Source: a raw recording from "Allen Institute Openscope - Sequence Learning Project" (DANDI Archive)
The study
Head-fixed mice on a running wheel passively watch three 2 s natural movie clips (A, B, C) while two-photon microscopy images four visual cortical areas at two depths each. Random-order sessions come before and after training on the fixed sequence A-B-C. The collection was made to test for learned prediction across areas.

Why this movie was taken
It is one routine excerpt, not chosen for its content, from a training session (repeats 435-445 of 500, 43 min in; one earlier training session on record). Awake male mouse 695164, 142 days old, Cux2-CreERT2;Camk2a-tTA;Ai93 (GCaMP6f in upper-layer excitatory neurons, brighter when a cell fires). Single plane in anteromedial visual cortex (AM), 255 µm deep. Left: fluorescence, fixed contrast. Right: dF/F against each pixel's median in this clip, 0 to +27%; flickering speckle is noise. Clip 0-59.32 s, 142 frames, about 0.42 s apart, each averaging 4 raw frames, so faster events are blurred; smoothed and shrunk, 1.21 µm per pixel. Motion-corrected by the authors; no further motion or bleaching correction. Clips run back to back: B at 0.8 s, C at 2.8 s, A at 4.8 s, then every 2 s in order. Mean running speed per 3 s is 28-53 cm/s until 48 s, 0 at 48-51 s, then 20-39 cm/s.

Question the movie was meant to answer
Which cells in this field change in fluorescence, when, and is there any relation to the clips or to running?

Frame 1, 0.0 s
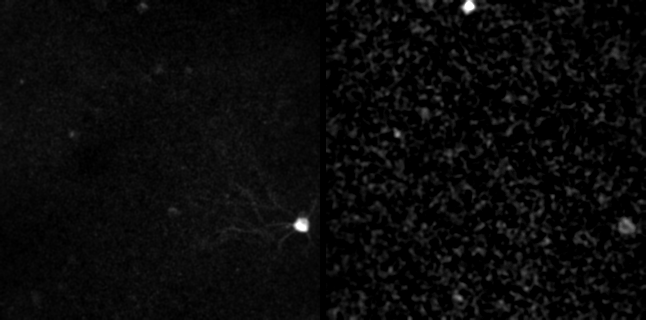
These are upper-layer excitatory neurons of the anteromedial visual area, a higher visual area, imaged at a depth probably in layer 2/3. When such a neuron fires, calcium enters through voltage-gated channels and binds GCaMP6f; fluorescence rises within tens to hundreds of milliseconds and fades more slowly as calcium is pumped out, so each flash reports a recent burst rather than single spikes. In other work, mouse visual neurons respond sparsely and are modulated by locomotion; in AM running speed goes more often with lower than with higher activity (PMC8967903). Here the mouse is running while a trained A-B-C sequence plays, so a cell could follow clip content, sequence position, running, or none of these.

At this moment clip A is in its second half and most of the field is quiet. One small cell at the edge of the field is clearly active, about a third above its own median, and a compact spot across the field is weakly raised. The brightest neuron, with dendrites spreading from its soma, is only modestly above its median, mainly around its rim. Its high resting signal therefore does not mean strong firing now; it probably reflects heavy indicator expression. The cell is not unresponsive in general: in another recording of this field, its soma and whole dendritic tree brighten together. The dim remainder could be silent, weakly expressing or out of focus. One frame cannot link any of this to the clip or to running.

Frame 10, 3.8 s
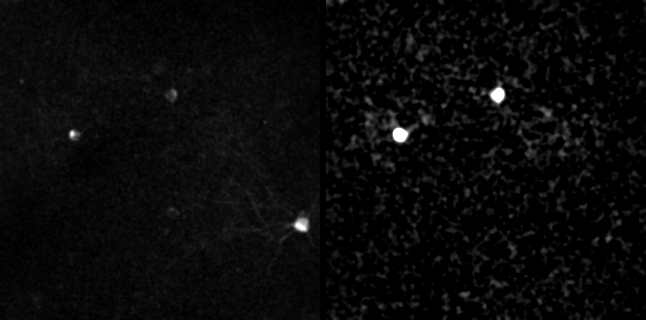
Two neurons fire in quick succession during the first second of clip C, after a clip B in which no clear somatic response appeared. The edge cell's calcium had fallen almost to baseline by the start of B, as expected when pumps clear calcium after a brief burst. The cell that was weakly raised at 0 s is strongly active by 3.4 s, about 0.6 s into C, and brighter still at 3.8 s, probably because further spikes add calcium faster than it is cleared. A second, separate cell, barely visible before, joins only at 3.8 s.

The different onsets suggest that the two cells respond to different moments in the clip rather than to one shared drive, but a single pass cannot exclude spontaneous firing. The mouse runs throughout, so running alone does not explain the timing. The brightest neuron's rim excess has gone while its soma stays bright; slight tissue movement could explain that ring as well as firing.

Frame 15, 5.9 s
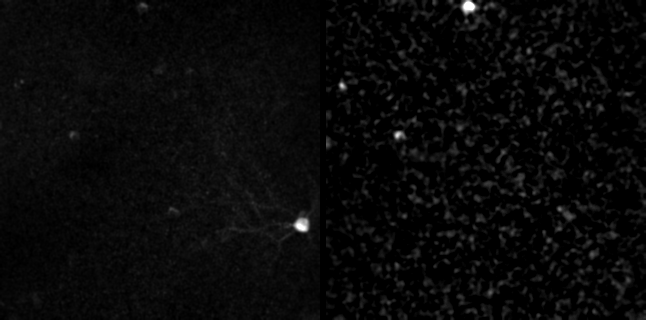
The two neurons that fired during clip C clear their calcium at different rates, and a third neuron fires during clip A. The later-starting C cell stays strong at 4.2 s, is weak by 4.6 s and is lost in the noise by 5.5 s, as expected after a brief burst. Its partner drops sharply by 4.2 s, then holds a lower level well into A and is only faintly raised at 5.9 s. That shoulder probably reflects a few further spikes or slow calcium clearance. The weak signal in this cell at 0 s may therefore have been the tail of an earlier C response.

A cell at the field's edge, quiet at 5.5 s, is strongly active at 5.9 s, 1.1 s into A. If it is the edge cell seen at 0 s, it has fired at almost the same moment in two passes of A, hinting at clip locking, though two events could coincide by chance. A tiny spot near another edge is weakly raised from 5.5 s, perhaps a process. The brightest neuron shows no clear response.

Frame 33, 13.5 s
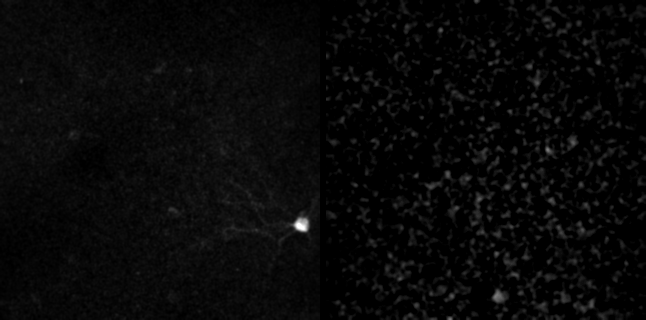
The A-responsive edge neuron fires again on the next pass of A, while other neurons take turns during B and C. It is quiet by 7.2 s, then active from 11.8 s, 1.0 s into A against 1.1 s before, still strong at 12.2 s and gone by 13.5 s. It is the same cell in the same place, which strengthens the case for clip locking, though two clear rises are still few.

During B, a neighbour along the same edge rises from 7.6 s and a soma deeper in the field joins it by 8.4 s, both strongly. Both have largely cleared by 9.7 s, as expected after brief bursts. Neither earlier C neuron fires in this whole pass of C, which weakens their link to C; instead a cell at a corner of the field flashes at 10.1 s, 1.3 s into C, and is almost cleared one frame later. Responses may vary from pass to pass.

A tiny spot among the brightest neuron's dendrites turns on at 7.6 s and fades more slowly, with a trace left at 10.9 s; it may be a dendritic segment or another cell's process. At 13.5 s, only a weak patch, perhaps a soma, stands out. The mouse ran throughout, so running alone cannot explain this turn-taking.

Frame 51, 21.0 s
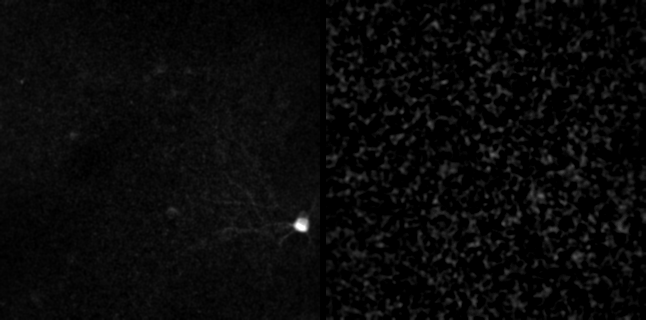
The neurons keep taking turns while the mouse runs. At 14.7 s, near the end of B, a single soma is strongly active, having begun to rise at 14.3 s, and by 16.0 s, during C, its calcium has fallen into the noise, as expected after a brief burst. The weak patch seen at 13.5 s has also gone.

Two edge neurons then fire close together in A. The A-responsive cell rises at 17.7 s, 0.9 s into the clip, but more weakly than before, about 14% against roughly 30-37%, and is fading by 18.5 s. Its neighbour, the cell that fired during B at 8.4 s, peaks much higher at 18.1 s and is the stronger of the pair at 18.5 s. The neighbour nearly clears by 19.4 s and then rises again to 20.2 s, 1.4 s into B. That second rise needs new spikes, so the neighbour spans A and B while the A-responsive cell keeps to A.

A small soma with visible resting fluorescence is weakly raised at 17.2 s, early in A, and again at 19.8 s, mid-B, but not between. It lies where the stronger C neuron fired at 3.8 s, so this cell is not selective for one clip. By 21.0 s, just into C, no soma is clearly active.

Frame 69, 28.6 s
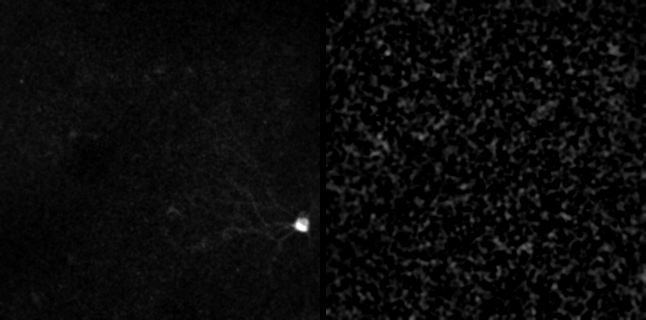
Three neurons or processes become active together in A, then most of the field falls quiet through B and C. A small soma with visible resting fluorescence begins to rise at 23.1 s and is strongly active at 23.6 s, 0.8 s into A; it is the cell raised at 17.2 and 19.8 s, and the one that fired strongly in C at 3.8 s. It is in the noise by 24.8 s, as expected once calcium is cleared after a brief burst. It has now fired in all three clips, so it does not prefer one.

The A-responsive edge neuron is only starting to rise at 23.6 s and peaks at 24.0 s, 1.2 s into A, at about its usual strength, so this is a full response at its usual delay. It is nearly cleared as B starts. A weaker spot beside it leads it, peaking at 23.6 s and fading as the neuron peaks, so the two are probably separate cells or processes.

A weak pair of patches, perhaps one soma out of focus, follows at 25.2-25.7 s in B, and only weak spots at the edges appear during C, at 27.3 and 28.6 s. The brightest neuron's soma stays steady. Running continues through both active and quiet periods, so it does not by itself drive these cells.

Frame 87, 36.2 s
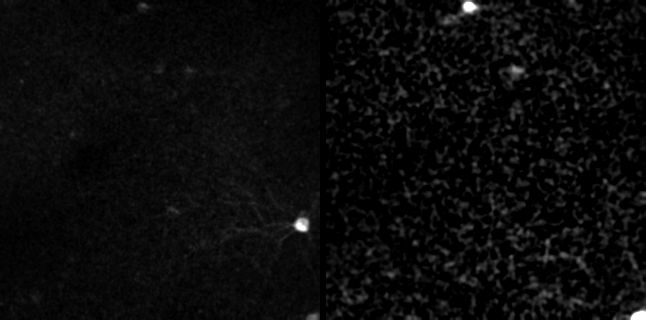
A neuron at the corner of the field fires the strongest burst of this interval early in A, and calcium fills its dendrites. Its soma is quiet at 34.9 s, far above baseline at 35.3 s, 0.5 s into A, and stays high until 36.2 s. Several branches converging on it are raised at 35.3 and 35.8 s and have faded by 36.6 s, before the soma has cleared. Back-propagating spikes could carry calcium this widely, and thin branches clear it faster than the soma.

The A-responsive edge neuron fires on both passes of A here, rising at 29.9 s, 1.1 s into A, and at 35.8 s, 1.0 s into A, with a peak at 36.2 s. The response now recurs on every pass since 5.9 s, which makes chance unlikely, but a fixed order cannot separate clip content from sequence position.

B is quiet but for weak patches, and during C one small spot is weakly raised. At 34.9 s, about 0.1 s into A, a soma with visible resting fluorescence is active along with a thin process, perhaps its dendrite. So early a signal could be a late C response, spontaneous firing or anticipation; averaging blurs the onset. It clears by 36.2 s. Another soma rises weakly at 34.9 s, dips, and peaks at 35.8 s, so it probably fires twice. Running continues throughout, so it does not explain this timing.

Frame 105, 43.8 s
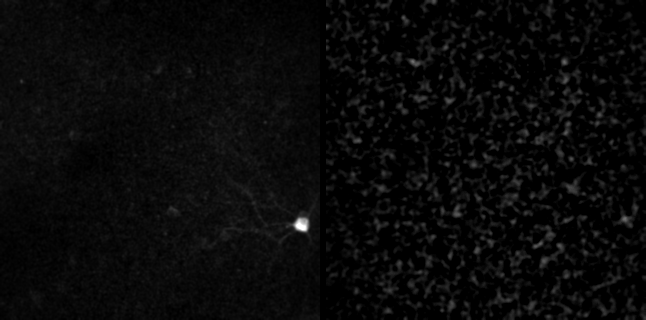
The edge neuron fires in yet another pass of A, while one soma is active in different clips. The edge neuron rises at 41.6 s, 0.9 s into A, peaks at 42.1 s, and its calcium has cleared by 43.8 s, during B. The signal comes from the same place each time and has now appeared in every pass of A since 5.9 s, so clip locking is the best reading.

The soma that peaked at 35.8 s behaves differently. It is quiet at 37.4 s, strongly active at 38.7 s as B ends, weaker at 40.0 s in C, and strongest at 40.8 s, within a frame of A's onset, fading by 42.9 s. The second rise needs new spikes, not just slow clearance. It was also weakly raised as A began at 16.8, 28.8 and 34.8 s, so a variable response to the change into A is possible, but the B firing argues against simple selectivity for one clip.

A corner cell is active only at 40.0 s, 1.2 s into C, where a cell flashed at 10.1 s, 1.3 s into C; two of seven complete passes of C are too few to call it locked. Running continues throughout, so it does not time these bursts.

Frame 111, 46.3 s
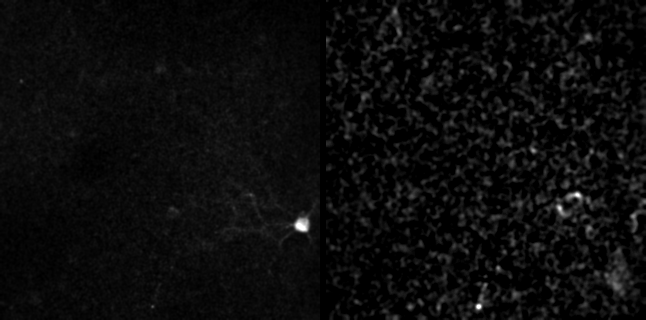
Thin processes, rather than clear cell bodies, carry most of the activity here, as clip B gives way to C. One bead at the field's edge is raised at 44.2 s, 1.4 s into B, and by 44.6 s a row of beads has joined it. The beads are probably boutons along an axon filled with calcium by spikes, although a dendrite passing in and out of focus could look similar. Frame averaging prevents reading a direction of travel.

A separate short segment among the brightest neuron's dendrites turns on at 44.6 s. Both stay strong until 45.9 s, suggesting repeated spiking or slow clearance, then fade by 46.3 s. Neither showed any response in the seven complete passes of the sequence before this, so they do not follow a clip reliably. The spot raised among these dendrites at 8.4 s lay about 17 µm away and is a different structure.

At 46.3 s an arc extends from the fading segment as the brightest neuron's rim brightens, so slight tissue movement is likelier than new firing.

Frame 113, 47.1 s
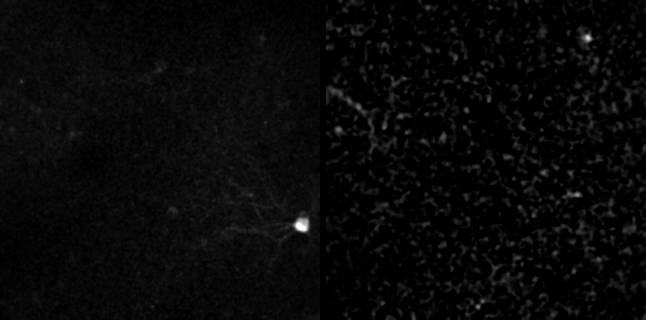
One soma fires at the C-to-A boundary. It is faintly raised at 46.3 s, strongly active at 46.7 s as C ends, and weaker at 47.1 s, 0.3 s into A, so a brief burst probably ended and calcium is being cleared. The rise begins before A, so it cannot be a response to that clip; a late-C response, anticipation of A or spontaneous firing all remain possible.

The beaded process and the short segment among the brightest neuron's dendrites finish clearing together. By 46.7 s the process has shrunk to its brightest bead at the field's edge and the segment to a faint bar, and both are nearly lost by 47.1 s. The arc beside the segment is gone by 46.7 s along with the rim excess, which supports tissue movement over firing as its cause.

At 47.1 s a long thin process, probably a dendrite, appears at the opposite edge of the field. Calcium could have filled it after spikes, but more of the brightest neuron's dendrites also become visible, so a slight focus shift may have brought it into view.

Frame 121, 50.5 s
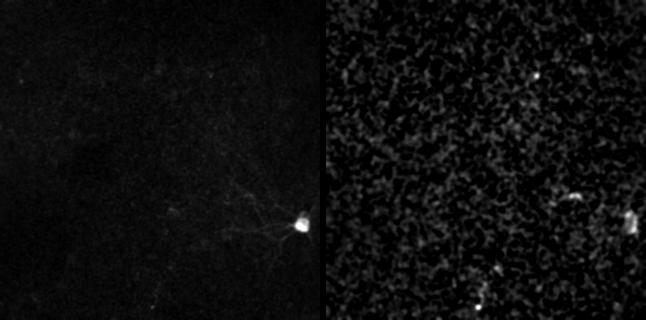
A beaded process, probably an axon, and the short segment among the brightest neuron's dendrites become active together again, as they did around 44.6 s. Both are strong by 47.5 s, 0.7 s into A, and stay high to 48.4 s. They then fade together, are nearly lost by 50.1 s, and return weakly at 50.5 s, late in B. This shared timing suggests that they belong to one neuron or share a drive, probably repeated spiking. Their earlier onset fell late in B, so they do not follow one clip. They switch on before the 48-51 s period of no running and fade within it, so stopping probably did not start them.

The A-responsive neuron misses this pass: its signal stays at baseline in every frame of A and the following B, after eight responses in eight passes. Sideways movement does not explain this, because the brightest neuron's soma is displaced by less than 0.3 µm through the expected response time. A shift in depth, a chance failure or a change of state as the mouse slows to a stop all remain possible, and one pass cannot choose between them.

The brightest neuron's one-sided rim excess grows from 49.2 s, as its soma shifts sideways by about 0.4-0.7 µm; tissue movement as the mouse stands still is likelier than firing.

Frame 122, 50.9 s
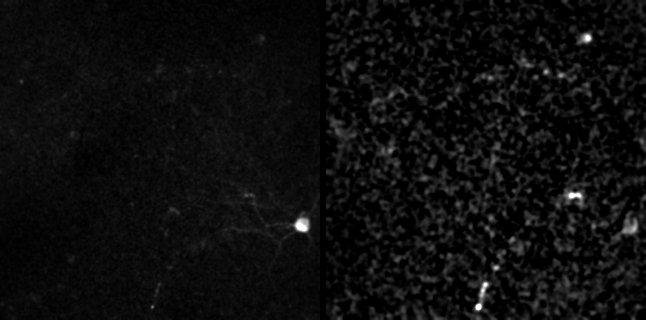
The beaded process and the short segment among the brightest neuron's dendrites strengthen together for the third time, as clip B gives way to C. Both were weak or moderate at 50.5 s and are strong at 50.9 s, which supports a shared source or drive. Two of their three rises now fall late in B, but the rise during A argues against simple clip locking.

Tissue movement contributes less than firing. As the segment sharpens from an arc into two beads, the brightest neuron's rim excess weakens and a different set of its dendrites comes into view, so a small focus shift may alter their shape. Yet the same pair also brightens together in another recording of this field while the mouse runs steadily, which a focus shift at this stop cannot explain.

A separate, compact soma fires in the same step: it is faint at 50.5 s and strongly active at 50.9 s. It is the cell that fired at 46.7 s, then at the end of C, so it too follows no single clip; spontaneous firing or an input shared with the processes could explain it. Elsewhere, a weak row of small spots may be another axon's boutons.

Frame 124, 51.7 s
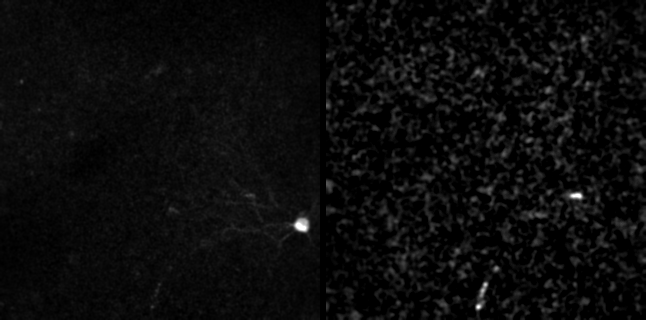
The compact soma's burst ends early in C, and its calcium clears quickly. It peaks at 51.3 s, 0.5 s into C, about 20% above baseline, and has fallen to about 5% by 51.7 s. Other somata here, including the A-responsive edge neuron, have dropped as steeply within one frame, and this cell's previous burst, at 46.7 s, also faded within a second, so clearance after a brief burst is enough to explain the loss.

The plane may also shift slightly as the mouse resumes running: in the same frame the brightest neuron's soma returns to its usual position, by about 0.3 µm, loses its rim excess, and shows a finer set of dendrites. That could help remove the row of small spots, which vanishes together with the soma.

The beaded process and the short segment both outlast this change. The process dims, while the segment passes from two beads through an arc to a short bar but remains strong. Lingering calcium or further spikes could sustain them, though movement makes their shape hard to interpret.

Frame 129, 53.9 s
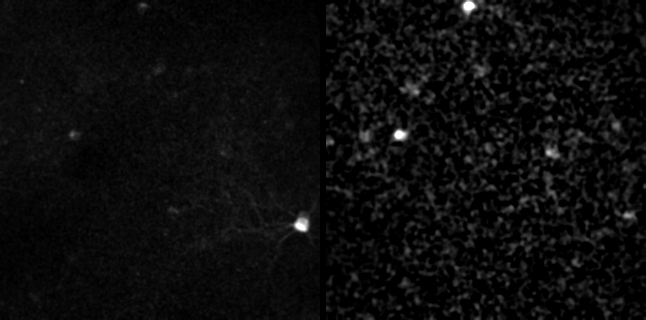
Two neurons fire together about 1.1 s into clip A, after a quiet spell from late C into early A. One is the A-responsive edge neuron; it is in the noise at 53.4 s and strongly active at 53.9 s, matching the 0.9-1.2 s delay of its earlier rises. It is responding again after missing the pass near the stop, so that silence was temporary. The other, a soma with visible resting fluorescence, rises in the same step; it is the cell that fired early in A at 23.6 s and in C at 3.8 s.

Several weaker patches, perhaps other somata, accompany them, suggesting a common visual drive. A small rim excess on the brightest neuron points to some tissue movement, but that alone is unlikely to explain two such strong, compact rises.

The short segment dims sharply by 52.2 s and the beaded process is nearly gone by 52.6 s, through calcium clearance, a focus change or both. Running has resumed, but the mouse also ran through the quiet spell, so running alone does not set this timing.

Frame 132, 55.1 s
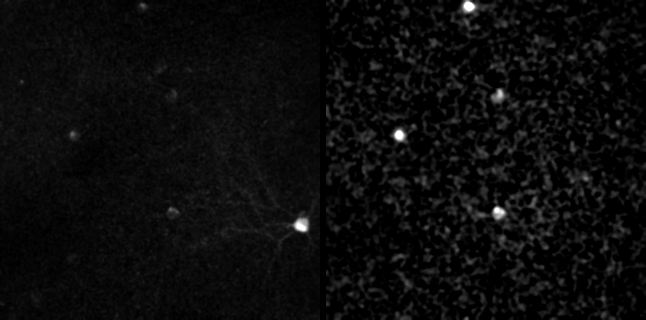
Activity passes from neurons responding in late A to two others at the start of B. The A-responsive edge neuron stays at its peak from 53.9 to 55.1 s, 0.3 s into B, longer than in any earlier pass, so it probably keeps spiking. The soma that rose with it instead peaks at 54.3 s and has lost about half its signal by 55.1 s, as its calcium clears. One of the weaker somata seen at 53.9 s is clearest at 54.3 s, fades at 54.7 s and is in the noise by 55.1 s, as expected after a few spikes.

By then two other somata are raised. One is faint at 54.7 s, so its rise may begin in late A; it lies where the second C neuron fired at 3.8 s. The other, with visible resting fluorescence, turns on in a single step and is the soma that was active as A began at 34.9 s. Each has therefore now fired around two different clips. A response to B's onset is possible, as are a late-A response or spontaneous firing, and averaging blurs the distinction. The brightest neuron's dendrites change slightly, so a small focus shift may contribute, but its soma stays steady. Running continues throughout.

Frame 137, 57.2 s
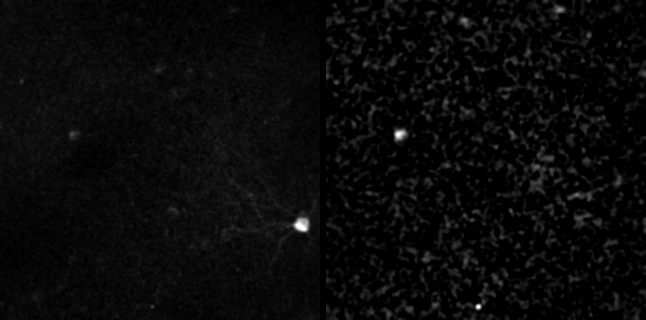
One neuron fires a second burst during clip B while most others that were active around the A-to-B change fall quiet. The soma that rose with the A-responsive edge neuron dims slightly by 55.5 s, then becomes brighter than before at 56.0 s, 1.2 s into B, and peaks at 56.4 s. Clearance can only lower the signal, so this rise probably needs new spikes. It stays strong until C begins at 56.8 s and drops sharply by 57.2 s. Activity in late A and again in mid-to-late B argues against simple preference for one clip.

The edge neuron instead fades steadily and is almost lost by 56.4 s, as expected if its spiking stopped around the end of A and calcium was then pumped out. Of the two somata raised at B's onset, one clears by 56.4 s. The other falls by 55.5 s but rises again to a second, weaker peak at 56.4 s, in step with the rebursting soma; the same two cells fired together at 3.8 s, so they may share an input.

At 57.2 s a single bead appears at the field's edge, in the place of the brightest bead of the beaded process, so that process is probably becoming active again. The brightest neuron's dendrites also change, so a small focus shift may contribute to these last changes.

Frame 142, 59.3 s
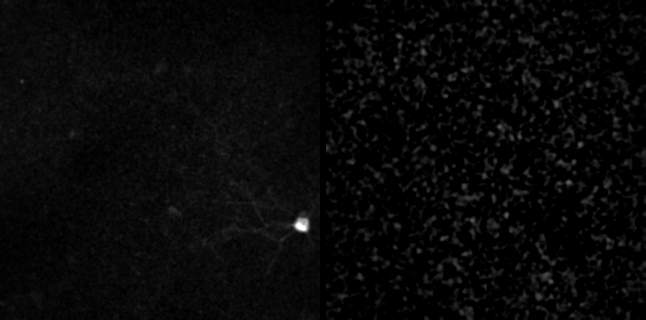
The beaded process and the short segment among the brightest neuron's dendrites fire together for a fourth time, early in C, and the field is then silent early in A. The edge bead that appeared at 57.2 s is joined by more of its row at 57.6 s, 0.8 s into C, and in that frame the segment also returns, as an arc, at about half its earlier strength. The segment is gone by 58.1 s and the beads by 58.5 s. Slight movement may shape the arc, but the repeated pairing again points to one neuron or a shared drive. The mouse is running, so the pair does not need a stop. The soma that burst again in B is lost in the noise by 57.6 s, as expected once spiking stops and calcium is pumped out.

A compact spot, perhaps a small soma or part of a dendrite, turns on at 58.1 s, 1.3 s into C, and clears by 59.3 s, suggesting a brief burst.

The recording ends 0.5 s into A, before the edge neuron's usual 0.9-1.2 s delay, so its silence is uninformative. It remains the best candidate for clip locking; most other activity looks irregular, and no cell clearly follows running.

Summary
Sparse firing passes between upper-layer AM neurons as the clips play. Spikes admit calcium, GCaMP6f brightens, and clearance dims it, often within about a second. A neuron at the field's edge fired in nine of the ten passes of A that could be judged, rising 0.9-1.2 s in, with peaks at 5.9, 12.2, 24.0, 30.3, 36.2, 42.1 and 54.7 s, a weaker one at 17.7-18.1 s, and one under way at 0.0 s. Other somata fired irregularly. One fired in C (3.8 s), A (23.6 s) and late A to B (54.3, 56.4 s); the edge neuron's neighbour fired in B (8.0, 20.2 s) and A (18.1 s); a corner neuron fired once, filling its dendrites with calcium (35.3-36.2 s). Quiet spells, as at 21.0 s, separated these bursts. From 44.2 s a beaded process, probably an axon, and a short segment near the brightest neuron rose together four times, last at 57.6 s. The brightest neuron's soma showed no clear response.

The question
Largely yes for clips, no for running. The edge neuron is the one convincing clip-locked cell: it rose in A at a near-constant delay and at no other time, and randomly shifting its trace within each cycle never matched this in 2,000 tries. Its only miss was the pass at 46.8-48.8 s. The fixed order cannot separate A's content from sequence position or prediction. A random-order recording of this field, six days earlier, shows no response there in seven presentations of A, but the mouse was still and the cell was partly out of frame. A second soma rose close to A's onset in several passes (17.0, 29.0, 34.9, 40.8 s) but also in B (38.7 s), so it is a weaker candidate. No cell clearly follows running: both active and quiet spells occurred during it. The paired processes and one soma (46.7, 51.3 s) were mostly active as running slowed and stopped, but one stop, with small movements at 49-51 s, is too little to test.

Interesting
1. The edge neuron stayed at baseline for one whole pass of A as the mouse stopped, then responded again at 53.9 s. Sideways movement was too small to explain it. Lower arousal could have made it less reliable, as responses across visual areas are more reliable during running (PMC8967903), or it may have left focus or simply failed. An earlier training recording favours simple failure: a cell in the same place followed A there too, nearer A's onset, and was weak or absent in about four of ten passes despite constant running. Confidence is low. Test: compare many running and still passes, with pupil and depth tracking.

2. The beaded process and the segment near the brightest neuron rose together at about 44.6, 47.5, 50.9 and 57.6 s (correlation 0.94 after 42 s), and also do so in two other recordings of this field, one with steady running. That makes movement at the stop an unlikely cause and one neuron, or a shared input, likely. Test: trace both in a volume stack and image them with a calcium-independent marker.

3. The brightest neuron stays bright with no clear somatic response here, yet in the random-order recording its soma and whole dendritic tree brightened for several seconds. It is therefore probably a heavily expressing but responsive cell that was quiet in this minute, although the sensor could still miss weak firing. Test: follow it across whole sessions against running and clip, and record its spikes.

